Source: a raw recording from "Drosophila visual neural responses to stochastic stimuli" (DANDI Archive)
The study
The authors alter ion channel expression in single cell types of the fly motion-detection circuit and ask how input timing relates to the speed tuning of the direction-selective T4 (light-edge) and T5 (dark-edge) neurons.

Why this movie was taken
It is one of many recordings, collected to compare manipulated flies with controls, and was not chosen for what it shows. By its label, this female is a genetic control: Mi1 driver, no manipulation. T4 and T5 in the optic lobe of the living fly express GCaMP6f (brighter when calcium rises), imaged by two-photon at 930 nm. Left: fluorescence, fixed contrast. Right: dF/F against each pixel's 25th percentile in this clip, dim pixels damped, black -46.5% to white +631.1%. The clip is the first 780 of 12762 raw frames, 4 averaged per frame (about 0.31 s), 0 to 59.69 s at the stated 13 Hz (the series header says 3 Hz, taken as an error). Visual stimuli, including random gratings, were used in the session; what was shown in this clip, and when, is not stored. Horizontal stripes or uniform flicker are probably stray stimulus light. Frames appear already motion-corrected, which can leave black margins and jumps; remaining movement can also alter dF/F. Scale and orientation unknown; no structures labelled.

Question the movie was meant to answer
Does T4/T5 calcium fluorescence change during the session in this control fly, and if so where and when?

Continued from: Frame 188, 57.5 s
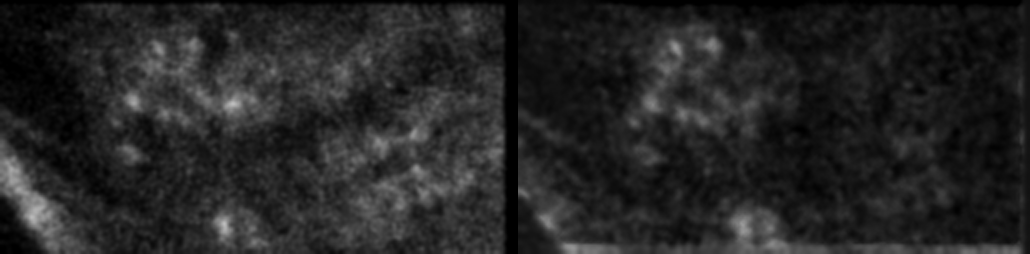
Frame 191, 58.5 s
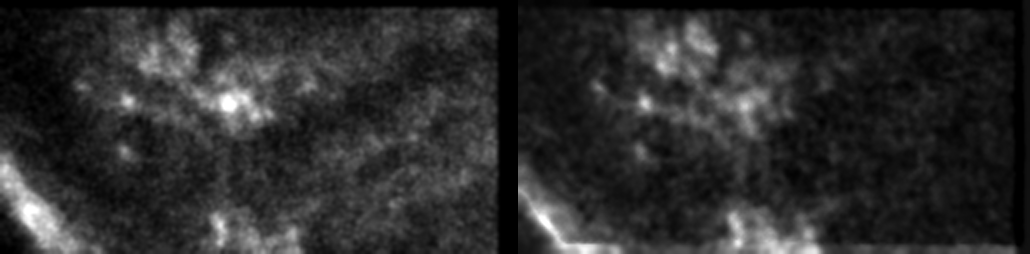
The T4/T5 response that began at 57.2 s keeps building and recruits the centre of the band. The upper branches grow into compact clusters and the outlying punctum sharpens, both gaining GCaMP6f signal mainly by 58.2 s. The central punctum climbs steeply over the same period, becoming the brightest spot in the neuropil, with its neighbours still strengthening toward the far side at 58.5 s. At the lower tissue edge, activity extends along the border to a new far patch.

The same order, outlying processes first and then centre and far lower edge, appeared at 8.9–11.1 s and 33.5–35.1 s. This supports repeated recruitment of the same retinotopic cells, perhaps by a similar moving stimulus, still a guess; here, though, the early group has not yet faded. The corner band brightens about threefold without widening, as in those episodes, so its rise is probably calcium too. The progressive rise at recognisable sites also favours calcium entry. The tissue drifts sideways only a little, though strands across the gap lose definition, so a small focal change probably contributes there.

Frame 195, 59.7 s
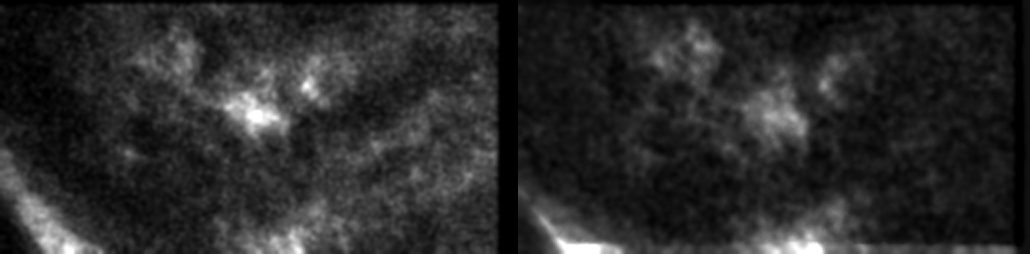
The T4/T5 response moves on along the band: the early outlying processes recover while the centre's far side and a neighbouring group farther along rise. The upper outlying punctum has lost about half its GCaMP6f signal by 59.1 s and most of it by 59.7 s, and the upper branches fade more gradually. The central puncta merge into a dense cluster by 58.8 s, and its highest dF/F passes to the far side by 59.7 s. Beyond it, a faint punctum grows in place into a compact group, while activity at the lower tissue edge moves from near end to far end.

The corner band joins this order, its peak passing toward the lower tissue edge by 59.1 s while the other end declines. The new group and an isolated, fading lower punctum keep their positions, so sideways drift explains the shift poorly. The early group's delayed fade now completes the order seen at 8.9–11.1 and 33.5–35.1 s. This strengthens the case that a similar moving stimulus swept the same retinotopic cells, though without stimulus timing it remains a guess. The clip ends with this response still under way.

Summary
T4 and T5 dendrites compare light- and dark-edge signals from neighbouring points in space, and their axons carry direction-selective output to the lobula plate. GCaMP6f reports calcium entering these processes as they depolarise. In this control fly, a brief broad rise at 0.3–0.6 s settled toward rest, and from about 8 s calcium rose in separate episodes. From 8.0 to 11.4 s, outlying processes led and the central band followed; a second, weaker pass began at 12.0 s, mixed with movement. Processes across the dark gap peaked at 14.2–14.5 s and decayed over seconds. Both sides were active at 22–30 s, in shifting local groups. A strong episode at 32–39 s began across the gap and in the centre, peaked centrally near 35.1 s, and also included a second outlying rise at 35.4 s. After a quiet stretch, responses returned at 45.5–53 s, with one group across the gap sustained to 51.4 s. From 57.2 s, the outlying-to-central order recurred and was unfinished at 59.7 s.

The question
Yes, for most regions. T4/T5 fluorescence changes in the central band, outlying branches, lower tissue edge, corner band and neuropil across the gap. The clearest evidence is 8.3–11.4, 13.8–17.2, 33.2–36.0, 48.3–51.4 and 57.2–59.7 s, against quiet frames such as 7.7, 44.3 and 56.0 s. Recognisable processes brighten in place while neighbours stay dim, and the same places respond about 24–25 s later, so calcium is the likely main cause. The corner band triples in brightness without widening, in order along its length, in all three strong episodes, so it is probably calcium too. Three other control flies show rises at similar times in the session, which points to shared visual stimuli rather than chance movement. Movement still prevents a clear answer for the thin fibre, field edges and part of the 12.0 s event. The clip cannot separate T4 from T5, assign layers, show direction tuning or identify the stimulus.

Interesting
1. Outlying processes led the centre at 8–11 s, 33–35 s and 57–59.7 s, while the lower edge and corner band were swept in parallel; weaker second passes followed at 12.0 and 35.4 s. This could be ordered retinotopic recruitment by a moving edge. High confidence in the main order, moderate in the second passes, low in the cause. Test: align to stimulus records, reverse the motion direction and map receptive fields.

2. Episodes began near 8, 32.5 and 57 s, and others near 22–24 and 46–47 s, with matching regions active about 24–25 s apart. Three other control flies repeat at 24.3–24.6 s. A repeating stimulus cycle explains this best, though the stimulus record is missing. Moderate to high confidence. Exceptions: the strong 14.5 s response across the gap was not repeated near 39 s, and the 33 s one had no counterpart at 8 or 57 s. Test: align full recordings to stimulus times, and compare the exceptions with motion-correction shifts and eye or body movement.

3. Processes across the gap stayed active for seconds (13.8–17.2 and 48.3–51.4 s), longer than many central puncta. This could mean prolonged drive, slower calcium clearance or different compartments. Low to moderate confidence. Test: present brief, matched stimuli to anatomically identified layers, with volumetric imaging and a calcium-insensitive marker.

